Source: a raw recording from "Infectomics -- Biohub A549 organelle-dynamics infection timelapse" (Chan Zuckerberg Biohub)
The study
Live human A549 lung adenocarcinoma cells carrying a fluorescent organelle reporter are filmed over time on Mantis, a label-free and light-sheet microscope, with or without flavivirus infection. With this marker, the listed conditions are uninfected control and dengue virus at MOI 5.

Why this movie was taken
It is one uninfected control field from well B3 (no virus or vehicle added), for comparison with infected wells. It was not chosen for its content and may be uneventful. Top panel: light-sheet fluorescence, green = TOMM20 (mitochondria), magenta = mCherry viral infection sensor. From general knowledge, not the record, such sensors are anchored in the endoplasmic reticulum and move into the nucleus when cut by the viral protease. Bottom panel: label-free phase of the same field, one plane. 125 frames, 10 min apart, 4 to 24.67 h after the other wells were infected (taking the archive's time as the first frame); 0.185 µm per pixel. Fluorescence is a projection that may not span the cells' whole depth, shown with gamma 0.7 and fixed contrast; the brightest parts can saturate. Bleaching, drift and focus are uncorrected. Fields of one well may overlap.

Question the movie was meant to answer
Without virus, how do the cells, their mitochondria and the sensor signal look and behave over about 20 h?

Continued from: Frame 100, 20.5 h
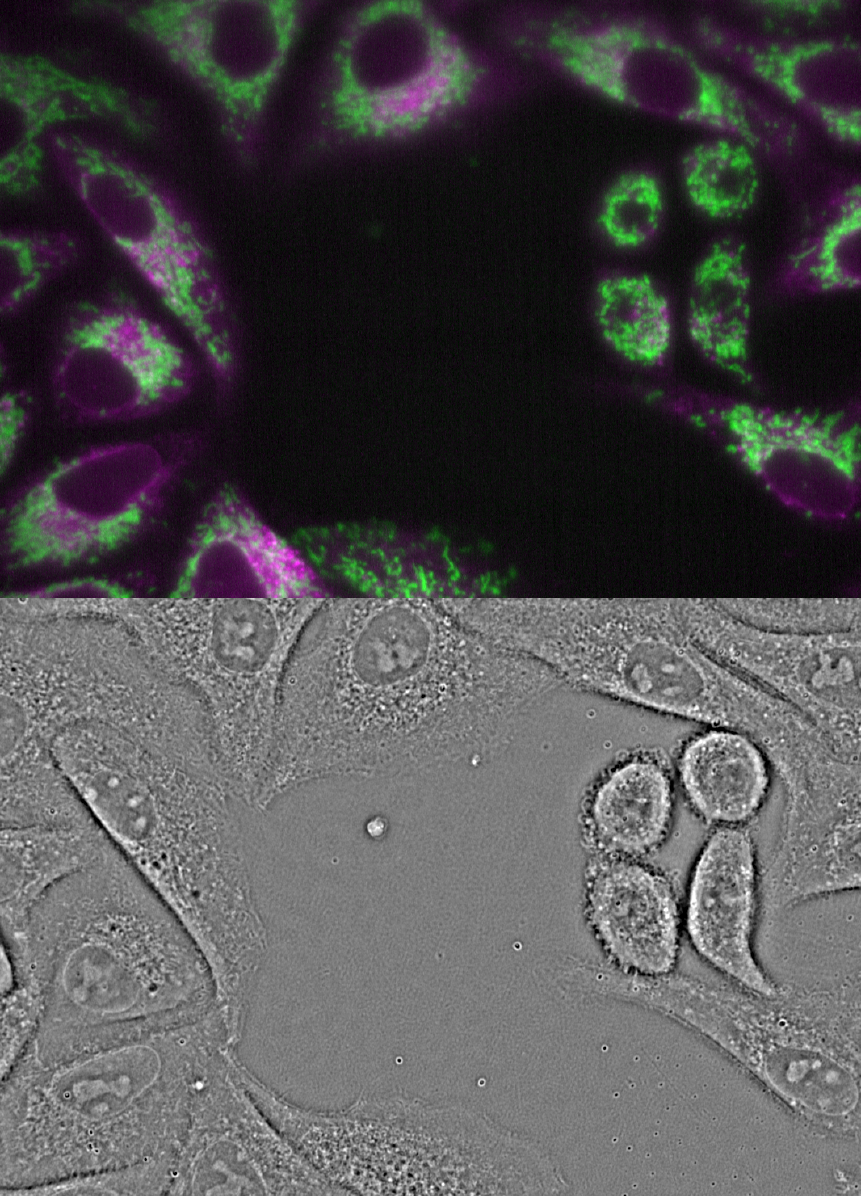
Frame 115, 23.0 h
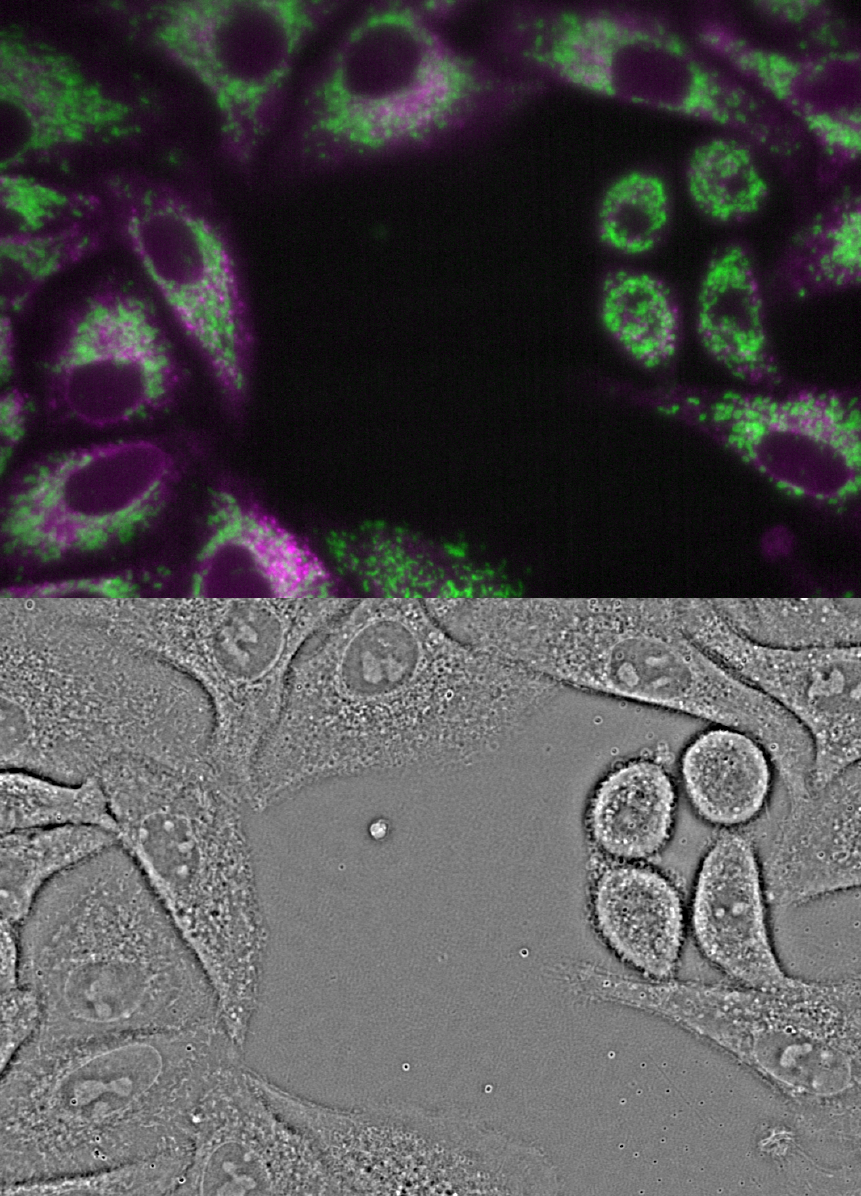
The cells stay in interphase, with no division visible, and the isolated cell's right daughter changes from an elongated to a more compact, spread shape. From about 21.0 h a thick, pointed cell returns from the left margin and touches its upper end, re-entering ground vacated earlier. The daughter's nucleus then moves about 10 µm toward its lower end, mostly after 21.3 h, as the upper end shortens and the lower end stays roughly in place. Displacement by the neighbour, actomyosin contraction or both could cause this. The body narrows at 21.7 h while its border with the large lower cell's upper daughter bows outward; by 22.7 h the border is straight again, the free-edge lamella has broadened, and mitochondria line the nucleus's outer flank.

In that upper daughter, the mitochondrial cap swings back above the nucleus by 21.7 h, showing that its earlier shift is reversible.

The triangular compact cell flattens briefly around 21.3–21.7 h, revealing nucleoli; all four remain thick seven hours after division. At 22.7–23.0 h a ruffling, sensor-positive tip without evident TOMM20 pushes in beside the lower-right cell, trailing fibres, so it is probably the leading edge of a cell outside the field. Sensor still largely stays out of clearly resolved nuclei.

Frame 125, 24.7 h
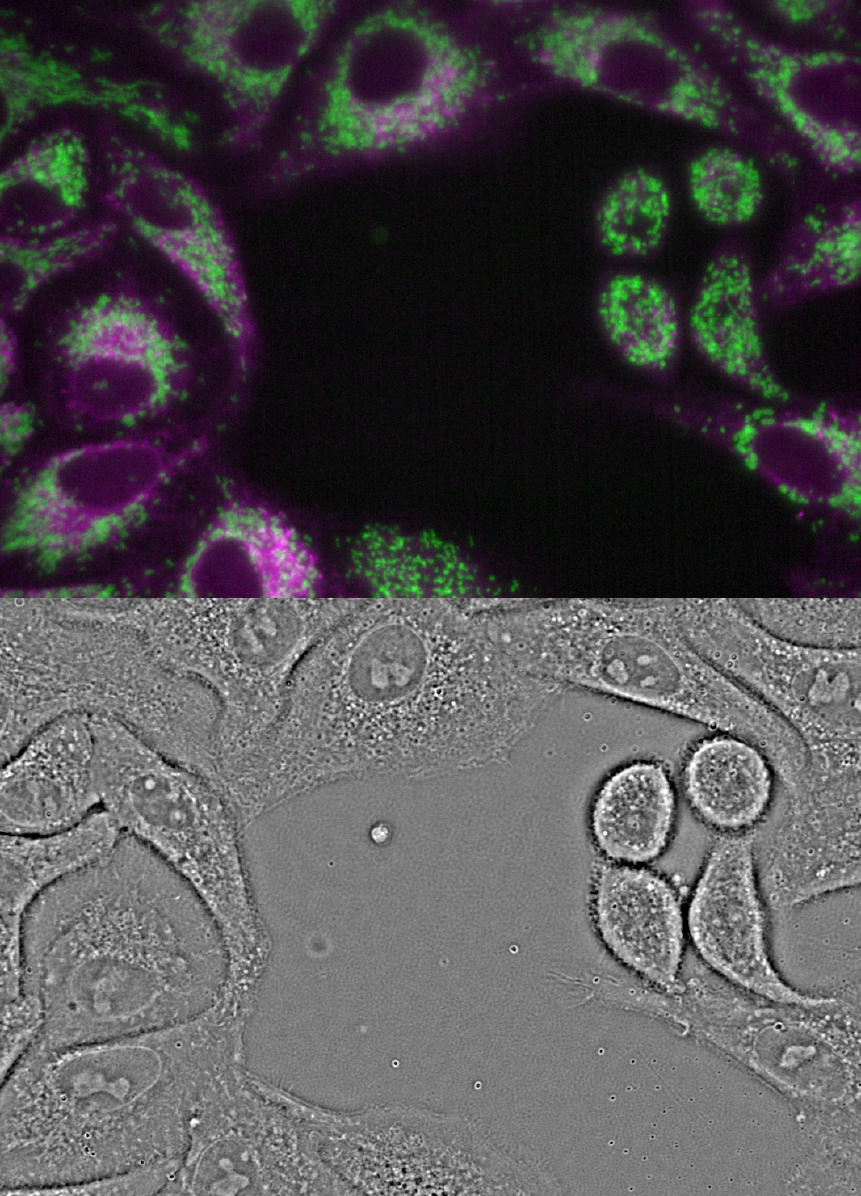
The cells end the recording in interphase, with no further division visible, while the left-hand group reshapes around its contacts. The thick left-margin cell advances and broadens against the isolated cell's right daughter. By 24.7 h its nucleus is visible, with mitochondria mainly ahead of it on the advancing side. The upper daughter of the large lower cell widens its lamella. From about 23.7 h its border with the right daughter bows outward for a second time, and the right daughter curves around it, probably through spreading pressure and altered contact tension, so this contact shape fluctuates.

Below the compact four, the cell's mitochondria leave its process and ring the nucleus by 24.2 h, repeating the earlier emptying while the tip stays anchored. The triangular cell lengthens its thin foot, yet all four remain thick about nine hours after division. The ruffling tip beside the lower-right cell pulls back by 23.3 h, but a faint sensor-positive sheet stays behind it and ruffles again, confirming a living protrusion from outside the field.

Sensor still stays largely outside clearly resolved nuclei, at about a third of perinuclear brightness, so the uninfected baseline includes division, migration and reversible mitochondrial rearrangement, without sustained nuclear accumulation.

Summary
A549 cells couple adhesion, shape and organelle position, and mitosis resets all three. Between divisions, the cells crawled and mitochondria rearranged around the nucleus, as when a crescent closed into a ring (4.0–6.7 h) or a front became a tail (9.8–12.2 h). Microtubule motors and actomyosin probably drive this. About eight divisions were seen or strongly implied: two near 7.2–7.3 h, one near 11.5 h, then at 13.0, 13.7, about 15.5–15.7 (two) and 16.3 h; an edge cell near 7.7 h is a probable ninth.

In the clearest case, nucleoli faded, mitochondria and sensor entered the former nuclear space, and the cell rounded on retraction fibres (13.2–13.5 h). Its daughters flattened and re-formed sensor-excluding nuclei by 14.0 h, with nucleoli following by about 14.3 h. The compact pair divided nearly together, yet its four daughters stayed mostly thick for nine hours. No division was visible after 16.7 h, while contacts and polarity kept changing. The central gap never closed.

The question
The movie answers this well for one field. Without virus, the cells stay attached, migrate and divide, with no clear death. Mitochondria are mostly perinuclear threads (4.0, 9.8 h), become more granular at mitosis (13.0–13.5 h), and then form caps or rings (16.7 h); several cells look more punctate by 24.7 h. The sensor stays ER-like and perinuclear, with bright clusters. In the clearly resolved nuclei measured from 14.8 to 24.7 h, the haze is about 0.2–0.4 of the perinuclear brightness. Nuclear overlap was transient (9.8–12.2, 17.3–18.0 h) or mitotic, and the projection cannot separate overlying material from true entry. In a dengue-infected field of the same experiment, by contrast, several nuclei are already bright at 7.2 h and most are by 13.5 h, many near saturation. One control field, with bleaching and focus uncorrected, still cannot set a false-positive rate.

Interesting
1. Mitochondria become more punctate in some cells. In the broad cell along the lower edge, mean TOMM20 object length (area-weighted) falls from about 4.8 µm at 13.5 h to 2.5 µm at 24.7 h; the compact four look similar, while a flat upper-left cell keeps long threads. Whole-field values fall only slightly here and in a second field of this well, and show no clear late fall in a control well without the sensor, so this is not a uniform effect of imaging. Fission under local stress could explain it; focus or thickness could mimic it. Confidence: high for the lower-edge cell's appearance, low for cause. Test with lower light dose, z-stacks, membrane-potential dye and DRP1 inhibition.

2. Compactness looks inherited. The pair divides within about 10 min of each other, and its daughters spread poorly, although one elongates. Cycle durations are known to correlate among related human cancer cells (PMC7018508). Shared adhesion or contractile state could explain the poor spreading, as could local substrate. Confidence: high for the behaviour, low for inheritance. Test by longer lineage tracking, replating, and paxillin and myosin imaging.

3. Sister cells first polarize in mirror image. After the 13.7 h division, mitochondria gather away from the sister, but one cap later swings round (17.3–17.7 h) and returns by 21.7 h. Inherited centrosomes may set this temporarily. Confidence: moderate, from one pair. Test with centrosome labelling and brief nocodazole after division.

